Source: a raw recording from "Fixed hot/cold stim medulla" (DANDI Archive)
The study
The authors image neurons in live larval zebrafish by two-photon microscopy while the water flowing past is warmed and cooled, asking how medulla neurons represent hot and cold.

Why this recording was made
It is one of many. Optical planes were recorded one after another, each during its own run of a similar 18 min temperature sequence. This is plane index 1 of fish 76 (5 days, nac -/-; Elavl3-H2B:GCaMP6s), aimed at the medulla; neighbouring regions may be included. Not chosen for its content, it may be uneventful. The one grey panel shows H2B:GCaMP6s in neuronal nuclei: each small spot is a nucleus, brighter when its neuron is active. Frames are 6.3 s averages, 0-1068 s, 0.893 µm pixels, so brief events are blurred. Smoothed, fixed contrast, no motion or bleaching correction; speckle is photon noise and focus may drift. Orientation is not given. Approximate water temperature: 24.7 °C to 30 s; 19.0 by 78; 24.8 by 103; 23.9 by 135; 30.1 by 161; 28.5 by 194; 33.5 by 224; 31.7 by 318; 18.4 by 415, held to 496; 24.8 by 541, held to 626; 32.0 by 659, held to 732; 25.7 by 806; 24.2 by 869; 18.5 by 924, held to 970; 28.3 by 1005; 25.3 by 1051; 30.1 at 1068.

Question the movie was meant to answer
Does nuclear fluorescence change with water temperature, and if so, in which spots, where, and during which phases?

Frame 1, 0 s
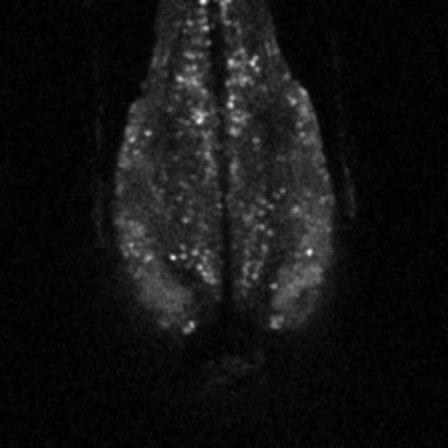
The hindbrain of this larva is at its starting state, in water near 24.7 °C, so its neurons show the baseline against which heating and cooling will be judged. Two roughly mirror-image halves flank a dark, nucleus-poor midline. The tissue narrows at one end, probably the caudal medulla toward the spinal cord, and widens at the other, probably the rostral hindbrain, where closely packed nuclei blur into flanking bands.

In other zebrafish work, trigeminal and other somatosensory neurons carry temperature signals from the skin to the hindbrain. Medulla neurons there transform them, some following temperature itself and others its rate of change, and pass them to circuits that control swimming. Firing admits calcium, which reaches the nucleus and brightens H2B:GCaMP6s over seconds, so the reporter gives a slow, smoothed record of activity. The coming cold and hot phases will test whether separate cells report each direction, and whether they adapt during holds.

Already, bright nuclei line both sides of the midline, and a few isolated ones stand out near the wider end, including one in each lateral half. They may be tonically active or simply express more reporter; one frame cannot tell these apart, and no temperature response can be assigned yet.

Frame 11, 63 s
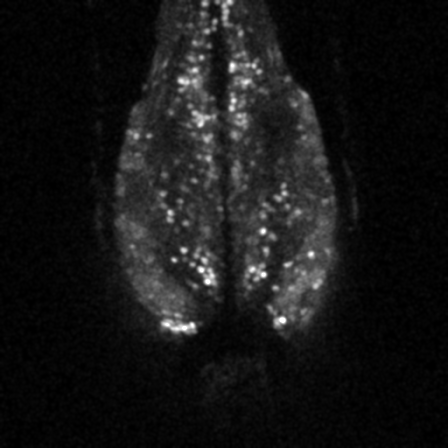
Neurons on both sides of the hindbrain become more active as the water cools, now to roughly 21 °C. Paired clusters beside the midline near the wide end stay near baseline through 31 s. Many of the same nuclei then brighten in place by 44 s and climb further to 63 s, along with scattered nuclei lateral to them and the paramedian columns toward the narrow end. H2B:GCaMP6s thus reports calcium building within about 15 s of cooling onset, consistent with cold drive reaching both halves, though swimming or arousal could also recruit them.

Nuclei at the medial tips of the flanking bands respond later and abruptly: weak at 50 s, they are among the brightest at 63 s, more extensively on one side. The band outline and texture also shift there, so a changed focal plane may contribute. Most of the band tissue brightens little, arguing against a global gain. With temperature still falling, cold level and cooling rate cannot be separated; the coming rewarming will help test this.

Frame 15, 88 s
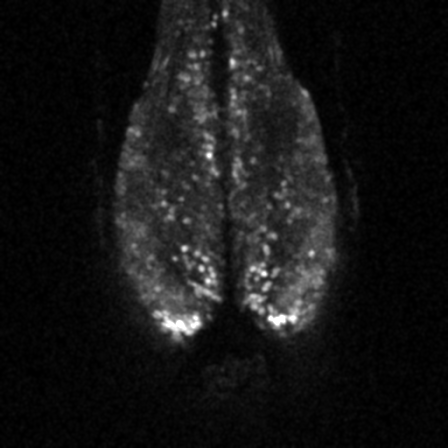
The cold response is now splitting by region. Scattered nuclei and the paramedian columns toward the narrow end hold near their 63 s brightness at 69 s, begin to fade by 75 s in places, and have clearly dimmed by 88 s, after cooling reversed near 78 s. Falling calcium in cold-driven neurons would fit, but slow H2B:GCaMP6s decay leaves cold level, cooling rate and adaptation unresolved. One paramedian nucleus brightens while its neighbours fade, and a nucleus in one lateral band flares only at about 69–75 s, so cells keep different time courses.

At the wide end, the medial band tips brighten and spread on both sides through 82 s and stay bright into rewarming, possibly as a slower or sustained response. However, elongated profiles appear beside one paired cluster by 75 s, and new nuclei beside the other by 82–88 s. This probably reflects tissue shifting through the focal plane, so some apparent recruitment, and some of the fading, may not be activity.

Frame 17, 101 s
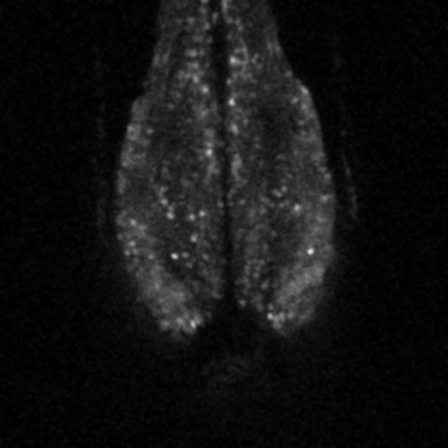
Activity in the cold-recruited hindbrain neurons is probably falling as rewarming continues, from about 21 °C to 24 °C. The most convincing evidence comes by 94 s: the paired paramedian clusters and both medial band tips dim, yet many of the same nuclei remain recognisable in place. The tips' brightness therefore outlasted the turn to warming only briefly, weakening the earlier idea of a sustained response. Calcium clearance after cold drive ends would fit, although cold level and cooling rate remain unresolved, and the elongated profile dims too, so a small focal change may contribute.

By 101 s that profile and most of the cluster pattern are gone on both sides, and differently placed nuclei appear. The tissue has also slid about 4 µm back toward the narrow end since 82 s, so it has probably shifted in depth as well, and these losses and gains cannot be read as silencing or recruitment. One nucleus in a lateral band instead brightens slightly from 88 to 101 s, but it was brighter still at 69 s, during cooling, so warming cannot be credited. The bright paramedian nucleus holds at 94 s and then dims.

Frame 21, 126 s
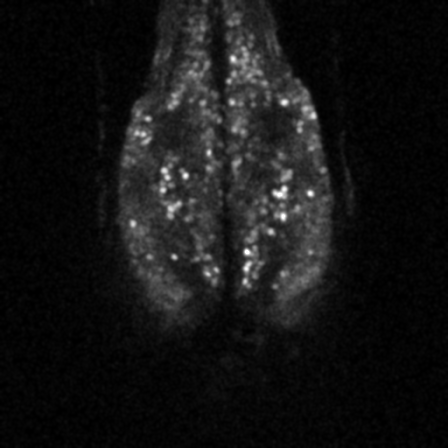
Many neurons on both sides of the hindbrain look brighter although the water is now nearly steady, easing only slightly below 24.8 °C, so this change has no strong thermal trigger. Between 107 and 119 s, paramedian nuclei toward the narrow end stay brighter than at 101 s, and an oblique chain in one half brightens largely in place. Calcium lagging behind the earlier rewarming, swimming or spontaneous activity could explain this, but so could focal drift after that warming. The medial band tips reach their dim resting level by 113–119 s.

At 126 s, bright clusters appear abruptly midway along both halves while much of the chain vanishes in the same frame. So sudden an exchange is probably mostly a shift in depth rather than mass recruitment and silencing. The layout does not resemble that of the paired clusters seen during cooling, so the view has moved to another level, where these midway neurons are already bright near 24 °C.

The band nucleus that brightened slightly during rewarming dims from 113 s, while an opposite band nucleus brightens by then. One isolated nucleus persists throughout, so the displacement is probably small.

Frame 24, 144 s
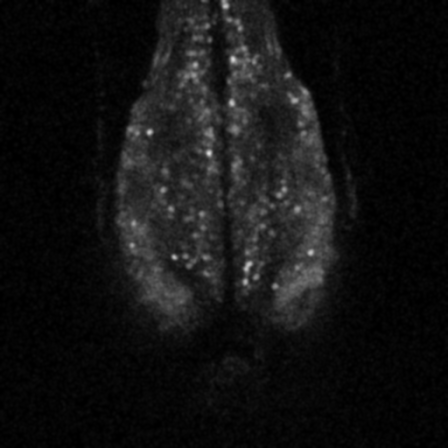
Hindbrain neurons show no clear collective warming response yet, although the water has begun rising and is now near 26 °C. The bright clusters in both halves mostly collapse by 132 s, before warming starts, and an oblique chain of nuclei, probably the one lost at 126 s, reappears in one half. Such a quick exchange strengthens the view that the 126 s pattern came mainly from a brief shift in depth.

The chain holds through 138 s, then dims by 144 s along with paramedian nuclei toward the narrow end. Falling calcium, perhaps as warming removes excitation or adds inhibition, would fit. However, other nuclei appear in the opposite half and the band outlines change, so depth is still drifting.

Against this dimming, a paramedian nucleus brightens from 132 to 144 s. It began before warming and was also bright at 126 s, making it a poor warming candidate. One nucleus medial to a lateral band peaks at 138 s and then falls, too briefly to assign to heat.

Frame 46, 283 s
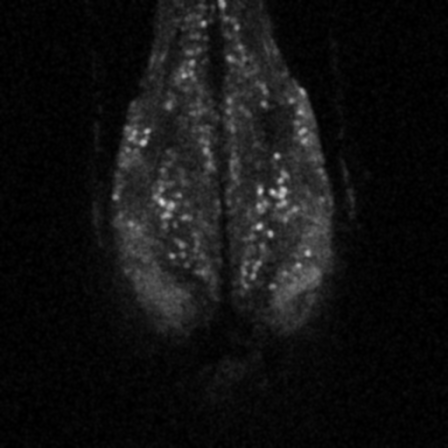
Paired groups of neurons midway along both halves of the hindbrain are now the best heat-activated candidates. Their nuclei are mostly dim at 144 s, bright at 157–170 s around the first warming peak, weaker at 188 s as the water eases toward 28.5 °C, then bright again by 214–239 s with the rise past 33 °C.

The first of these episodes is ambiguous. At 170 s their layout closely matches that of 126 s, when the same groups were at least as bright near 24 °C, so warming may only have returned the view to that level. This also explains why they outshine the hotter 214 s frame. The second is stronger. By 250–283 s the tissue has slid back and settled, yet many of the same nuclei stay bright near 32–33 °C, about twice their brightness in the opening 25 °C period. That favours sustained drive by heat over a response to warming rate alone.

Paramedian columns toward the narrow end do the opposite, dim at 170 and 214 s but brighter at 188 s, possibly reflecting heat suppression. The lateral-margin clusters nearer the narrow end differ between sides: one stays fairly bright through heating, whereas the other is brightest at 182–188 s, as the water eases, and weaker at 220–239 s.

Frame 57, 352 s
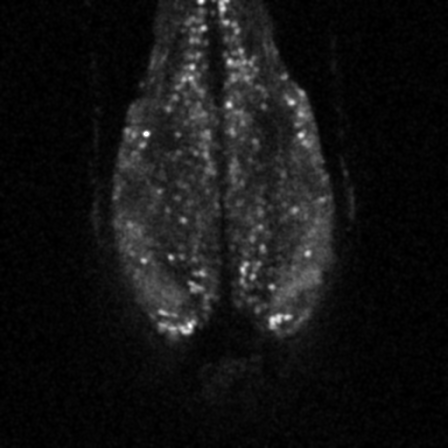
Neurons on both sides of the hindbrain switch from a heat-associated to a cooling-associated pattern while the water is still near 27 °C. The midway heat candidates stay bright through 314 s, despite flicker, then dim from 327 s and are nearly lost by 352 s. Their persistence during slow cooling and loss during the steep fall fit heat-sustained drive, possibly with active inhibition.

The paramedian columns toward the narrow end do the reverse, brightening from about 320–327 s, as expected if heat had suppressed them or falling temperature excites them. One lateral-margin cluster also rises to a peak by about 346 s. It peaked at 182–188 s too, when the water was likewise easing from heat, so some of its cells may report the onset of cooling. Both medial band tips, dark at 339 s, are intense by 352 s, about 34 s into cooling, much as at 63 s. Because the water remains above the starting 24.7 °C, absolute cold is not required; these cells probably sense cooling rate or a drop from recent warmth.

Elongated profiles have returned beside one paired cluster as the tissue slides toward the wide end, so a temperature-locked depth shift could mimic part of this switch.

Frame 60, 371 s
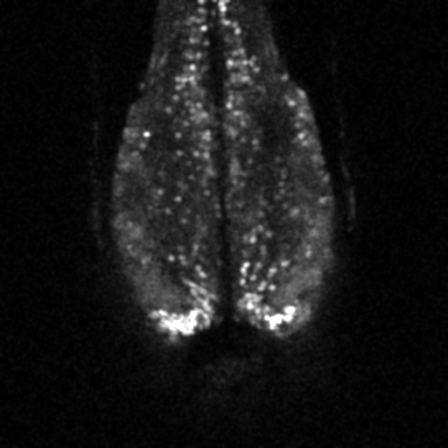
Neurons at the wide end of the hindbrain are strengthening and broadening their cooling response as the water falls from about 27 °C to 24.4 °C. Both medial band tips keep brightening, and by 358 s activity appears to reach toward the midline, into the elongated profiles in one half and a nuclear cluster in the other. That first step may include a depth shift. From 358 to 371 s, however, the layout largely holds while the tips still brighten, which better supports calcium building under continued cold drive.

The order repeats the first cooling only in part. The tips again respond after about 33 s and the elongated profiles within roughly another 12 s. The paramedian cluster beside those profiles, which led the tips in the first cooling, is still near its resting level, perhaps because it needs colder water. For the tips, the water is now about 6 °C warmer than at the same stage, so cooling rate or accumulated drop probably matters more than absolute temperature, although repeated tissue movement could also contribute.

Paramedian columns toward the narrow end stay active without a comparable surge. Meanwhile, one bright nucleus in each lateral band fades, perhaps through suppression or a small depth change, so this is not a global gain in fluorescence.

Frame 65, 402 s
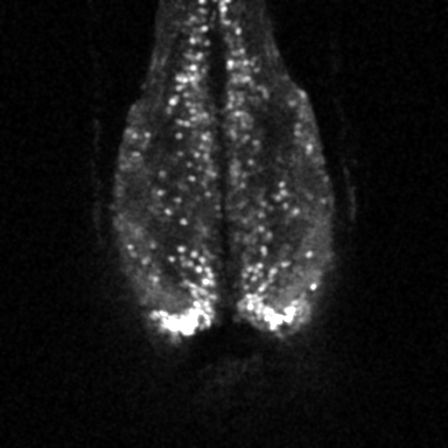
Cold drive is now probably recruiting a second, slower set of hindbrain neurons as the water falls from about 24 °C to 20 °C. The medial band tips stay intense, spreading slightly in one half, but are near the display's ceiling, so further calcium rise or early adaptation would be hidden. Beside one tip, a nucleus brightens by 377–383 s and others around it join by 390–402 s. Scattered nuclei midway along both halves also emerge from 377–383 s and mostly persist, while paramedian columns toward the narrow end strengthen. Staggered, lasting gains fit different cold thresholds or integration of the growing drop.

One nucleus at a lateral band margin rises from 390 s to become conspicuous by 396 s, whereas the isolated bright nucleus in the opposite half fades by 402 s, possibly through suppression.

The opposite paramedian cluster instead loses several bright nuclei by 377 s and is rearranged, so slow depth drift probably contributes to some gains and losses. The coming cold hold will help separate falling temperature from cold itself.

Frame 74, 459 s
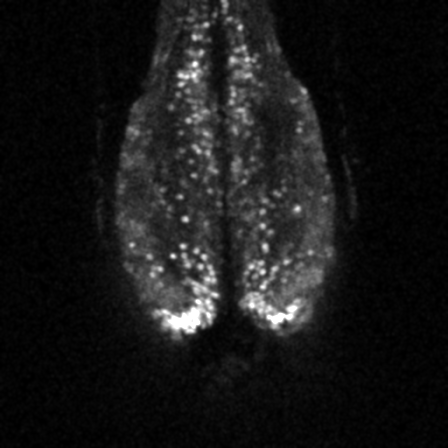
Neurons at the wide end of the hindbrain keep a strong cold response for more than 40 s after the water settles near 18.4 °C. Both medial band tips remain intense through 459 s, with the saturated zone shrinking only slightly, and the paired paramedian clusters keep many of the same nuclei bright, though about a fifth dimmer than near 421 s. H2B:GCaMP6s decay alone is unlikely to bridge so long, so these cells probably still receive drive from cold itself or from the drop below recent warmth. This weakens the weight I gave cooling rate at 371 s, though saturation could hide adaptation in the tips.

Other cells weaken more clearly once the temperature stops falling. The paramedian columns toward the narrow end peak by about 433 s, then lose roughly a quarter of their brightness within about 15 s, and scattered nuclei midway along both halves fade from about 427–440 s, as cells sensitive to falling temperature would. The conspicuous lateral-margin nucleus drops sharply between 415 and 421 s and then fades further, perhaps too abruptly for calcium clearance alone. Meanwhile, one lateral nucleus brightens during the hold, from about 440 s. The tissue also slides back about 3 µm toward the narrow end during the hold, so slow depth drift may explain some of these individual changes.

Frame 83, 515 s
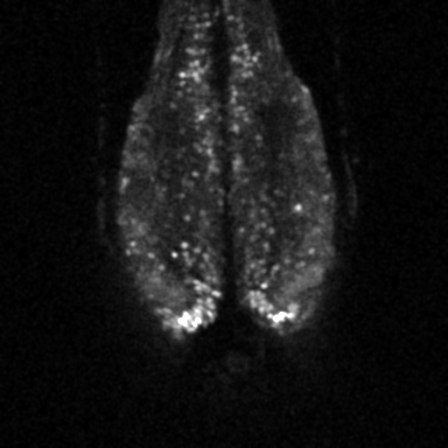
Hindbrain neurons hold their cold response to the end of the roughly 80 s hold, then weaken soon after rewarming starts. Both medial band tips and the paired paramedian clusters stay bright through 503 s. By 515 s, near 21 °C, the clusters and many midway nuclei dim on both sides, while the tips' saturated zone shrinks. The elongated profiles keep their layout, so falling calcium is likelier than a large depth shift, although small drift may contribute.

The midway nuclei that lasted through the hold now look cold-sustained rather than driven only by falling temperature. Many of these cells were bright at about 21 °C during cooling, near 396 s, so their output depends on thermal direction or history. Rewarming probably removes excitation or adds inhibition.

One lateral nucleus flares at 490–496 s, before warming starts, and fades by 515 s, so it may be spontaneous or swim-related. An isolated lateral nucleus and one cluster-edge nucleus stay bright, arguing against uniform dimming.

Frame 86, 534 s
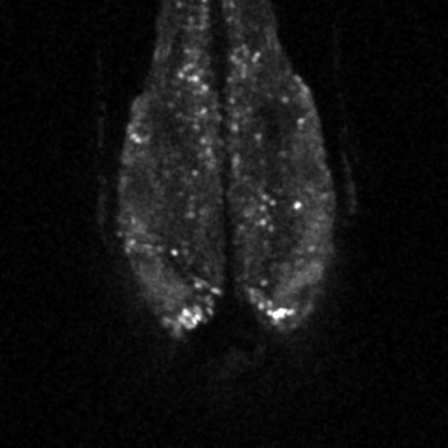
Cold drive to the hindbrain keeps falling as the water rewarms from about 21 °C to 24 °C, and cell groups lose it at different rates. The paired paramedian clusters dim step by step and are nearly gone by 528 s. The medial band tips decline more slowly, with separate nuclei re-emerging from the saturated zone, yet each keeps a bright core at 534 s. After the first, shorter cooling the same tips lost about two thirds of their signal within 13 s, so reporter decay alone probably does not explain this lag, and some cells likely still receive input.

The tissue again slides toward the narrow end during warming, about 2 µm from 515 to 534 s, and nuclei typical of another level begin to appear. Depth loss may therefore add to the dimming, although elongated profiles stay recognisable. A small group that appears abruptly midway along one half at 534 s, with others at both lateral margins, is more likely exposed by this shift than warming-activated, because the cells emerge together within one frame.

The isolated lateral nucleus brightens further from 515 s, but it had already risen during the cold hold, so it is not a convincing warming cell.

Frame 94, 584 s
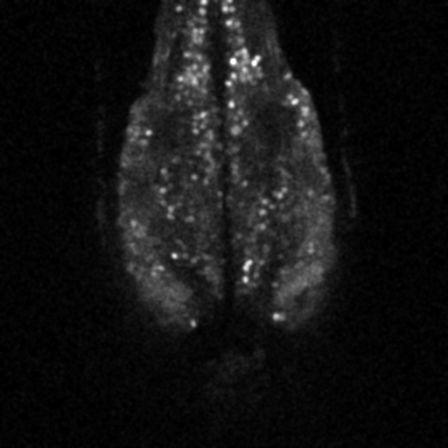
Cold drive to the wide-end hindbrain has almost run out now that the water holds near 24.8 °C. Both medial band tips shrink gradually from 540 s, leaving only one or two bright nuclei on each side by 578–584 s. Loss over tens of seconds is slow for the reporter: a related nuclear GCaMP3 falls by half in about 2 s in cultured neurons (PMC4244806), and these tips faded much faster at 88–101 s. Excitation built up during the long cold probably outlasts it and wanes gradually, although saturation hides the start. The elongated profiles also disappear by 559 s, so depth probably contributes.

Other neurons appear brighter without a new thermal trigger. Paramedian columns toward the narrow end strengthen, most clearly at 584 s, while oblique chains emerge midway along both halves and a few medial nuclei near the wide end brighten from 559 s. Over the same period the tissue slides back toward the wide end by nearly 4 µm, undoing its displacement during warming. A similar pattern followed the first rewarming, at 107–119 s. Repeated return of the focal plane therefore competes closely with post-cold recovery or rebound.

The isolated lateral nucleus is nearly lost between 540 and 553 s, at the greatest displacement, so depth explains it better than an end to warming.

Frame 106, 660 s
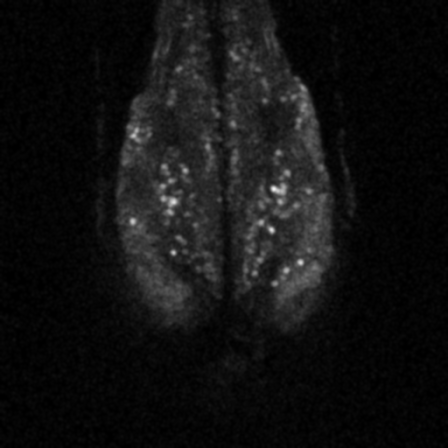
Warming switches hindbrain activity between two neuron groups, repeating the first heat response. During the 24.8 °C hold, the paramedian columns toward the narrow end stay active through 622 s, so mild temperature, without ongoing cooling, permits their firing. They weaken slightly by 635 s, near 27 °C, and collapse on both sides by 647 s. The midway groups brighten modestly by 635 s, strongly by 641–647 s, and remain bright at 660 s, near 32 °C. Many hold their arrangement, supporting renewed heat drive, while the columns are probably inhibited or lose excitation. Level and rate remain inseparable until the hot hold.

The column loss is faster than the medial tips' decline, which ends by 609 s, so depth may exaggerate it. Warming does slide the tissue about 4 µm toward the narrow end by 660 s, but the switch is under way at 641 s, before most of that movement, which favours activity.

The lateral-margin clusters separate: one, already bright before warming, fades by 653–660 s, while ring-like nuclei of the other remain. A medial wide-end group also disappears by 647 s, while nuclei along one band's inner edge stand out at 660 s, perhaps late heat-recruited cells.

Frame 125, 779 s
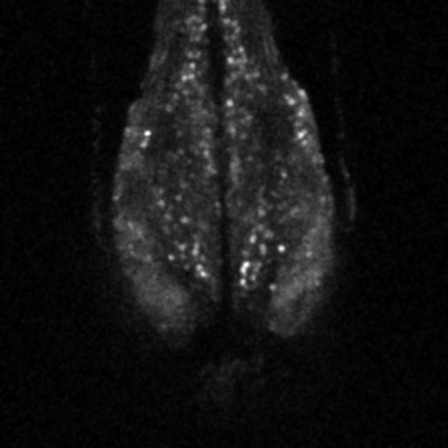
The midway neurons keep responding through the hot hold near 32 °C, so warming rate alone cannot drive them. Many of the same nuclei stay bright through 697 s, weaken somewhat on average by 716–741 s, with flicker, and persist at 760 s, near 29.6 °C. They mostly fade by 779 s, near 28 °C, as heat drive falls. The early weakening may be partial adaptation, but the tissue returns from its warming displacement over 666–704 s, so depth could account for it. After that return the groups remain clearly bright, which makes sustained heat drive the stronger conclusion. Nuclei along the band's inner edge flicker, dimming after 660 s but bright again at 729 s, so they are not simply heat-onset cells.

Paramedian columns toward the narrow end recover partly during the hold, then strengthen at 760–779 s, consistent with release from heat suppression. One lateral-margin cluster brightens from 760 s to 779 s, repeating its rise near 346 s as cooling from heat began. Paired medial nuclei near the wide end are visible by 741 s and intensify sharply by 779 s, making them cooling candidates, although drift may add to this.

The medial band tips stay dark about 47 s into this slower cooling, although the drop, roughly 4 °C, resembles that at 63 s. This restores some weight to cooling rate, but a depth change could hide them.

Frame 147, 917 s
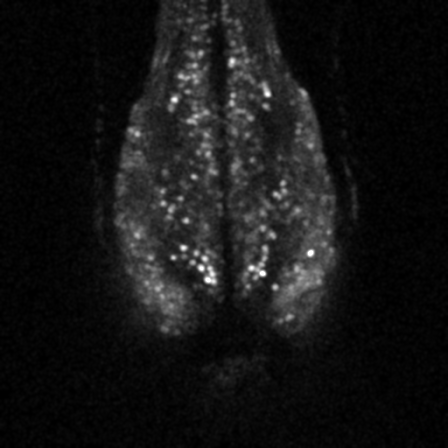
Two successive coolings activate overlapping but different hindbrain groups, separated by a lull when cooling nearly stops. The medial band tips respond after all by 804 s, near 26 °C, so my 779 s note caught a delay, not a failure. From 823 to 873 s, as the water eases only from about 25.5 °C to 24 °C, the tips and paired wide-end clusters largely fade. Their drive probably depends on falling temperature or recent warmth, and then adapts.

Renewed cooling revives activity modestly by 892 s and strongly by 917 s, near 19 °C: both clusters, scattered midway nuclei and the paramedian columns toward the narrow end brighten together. The columns were weak through the lull, so mild temperature alone does not sustain them, contrary to what the 622 s activity suggested.

The tips stay weak at 917 s despite the cold, possibly through adaptation, although altered cluster and band texture leaves depth possible. One lateral-band nucleus stays bright from 848 s throughout, independent of these switches.

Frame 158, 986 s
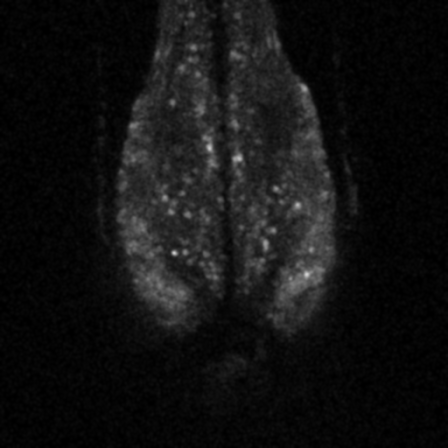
Hindbrain neurons extend their cold response into the hold near 18.5 °C, then lose it around the start of rewarming. The medial band tips, which I called weak and possibly adapted at 917 s, were only late: they brighten on both sides by 930 s, peaking near 949 s on one side and 961 s on the other. Elongated profiles again follow, faint at 942 s and clear by 955 s. Because the tips build after cooling has ended, they probably integrate cold slowly, although drift could contribute. Paired clusters persist through the hold, whereas several midway nuclei fade by 955–961 s, as cells sensitive to falling temperature would.

By 974 s, before the water has warmed by much more than half a degree, clusters and tips dim while the profiles remain, supporting falling calcium. By 986 s, still only near 22 °C, the tips, profiles, the steady lateral-band nucleus and most narrow-end column nuclei are lost. The tips thus fade within about 25 s, against more than a minute in the 500–600 s rewarming; this shorter, weaker cold response probably leaves less lingering excitation. The tissue has begun sliding toward the narrow end, about 2 µm since 974 s, so depth may add to the loss. A newly bright paramedian group on each side is thus only a tentative warming candidate.

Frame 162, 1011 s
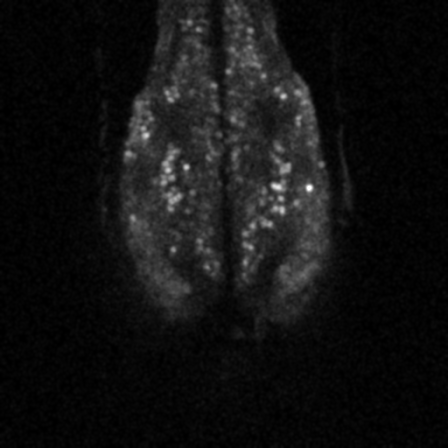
Warming seems to re-engage the midway neurons, but movement of the tissue accounts for much of what appears. As the water climbs about 9 °C from 980 to 1005 s, the brain slides roughly 6 µm toward its narrow end, its largest displacement so far, and the view slips to a clearly different depth. At 1011 s, with the water holding near 28.5 °C, paired groups appear midway along both halves, with lateral-margin clusters and a chain reaching toward the wide end. Only a few nuclei in one half precede them, by 1005 s; the rest emerge within one frame as the bands' outline retracts at the wide end. Their arrangement closely matches that of 126 s, when the water was near 24 °C and not warming. Neurons at this level may therefore be active across this range, so extra drive by heat is possible but unproven here.

The paramedian groups I proposed as warming candidates at 986 s fade by 999 s while warming continues, so neither temperature level nor steady warming explains them. An isolated lateral nucleus brightens between 993 and 999 s and holds to 1005 s, as warming-driven calcium might, but the depth is changing throughout. The brighter lateral nucleus at 1011 s lies elsewhere, so I cannot assume it is the same cell.

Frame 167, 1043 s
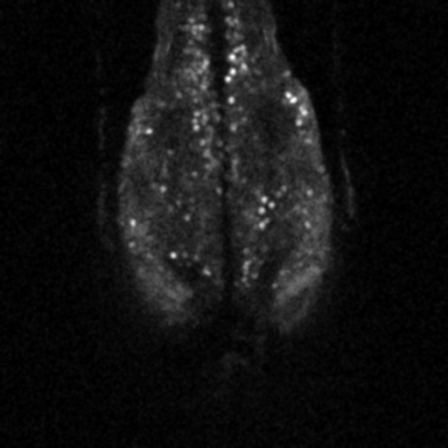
The hindbrain pattern changes again as the water eases from nearly 29 °C to about 26 °C, but the tissue is also returning from its large warming displacement, sliding about 5 µm back toward the wide end. The paired midway groups weaken by 1018 s, before cooling starts near 1020 s, and are largely gone by 1024–1030 s. Their layout changes in the first step and the bright lateral nucleus dims abruptly, so much of this loss is probably depth rather than the end of heat drive.

The opposite change repeats earlier coolings. A paramedian pair near the narrow end appears by 1018 s and stays bright, then the columns on both sides strengthen from 1030 s. Absolute cold is absent, so release from heat suppression or excitation by falling temperature would fit, although the returning depth may add to it. One lateral-margin cluster brightens sharply by 1024–1030 s and stays bright, as it did near 346 and 779 s when cooling from heat began, while its counterpart fades after 1030 s. The medial band tips stay dark after more than 20 s of this slow cooling, much as at 779 s.

A compact midway group in one half also remains bright. It first appeared by 1005 s with the displacement, so it may belong to the level now in view.

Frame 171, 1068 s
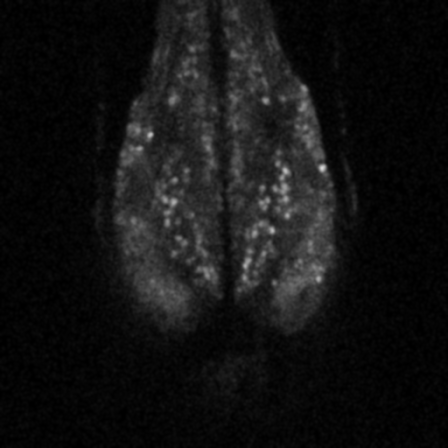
Renewed warming probably switches hindbrain activity from the narrow-end columns to the paired midway neurons again. Columns and the lateral-margin cluster begin weakening by 1049 s, before warming starts near 1051 s, so heat suppression cannot explain their whole decline. One paramedian nucleus stays bright to 1062 s, then is lost. The compact midway group fades by 1055 s, as the tissue completes its return to its usual level, so depth explains it at least as well as falling heat.

Near the wide end, medial nuclei in one half brighten by 1055 s, too near the turn to assign to heat. By 1068 s, near 30 °C, midway groups and medial chains stand out on both sides. They emerge largely within one frame, so movement may contribute, but the tissue has slid only about 2 µm and their arrangement matches that of the sustained hot periods rather than that of 1011 s. Renewed heat drive is therefore the likelier reading.

Overall, fluorescence follows temperature: midway groups favour heat, while medial band tips and paired clusters favour cooling or cold. Temperature-locked movement leaves many single-cell assignments tentative.

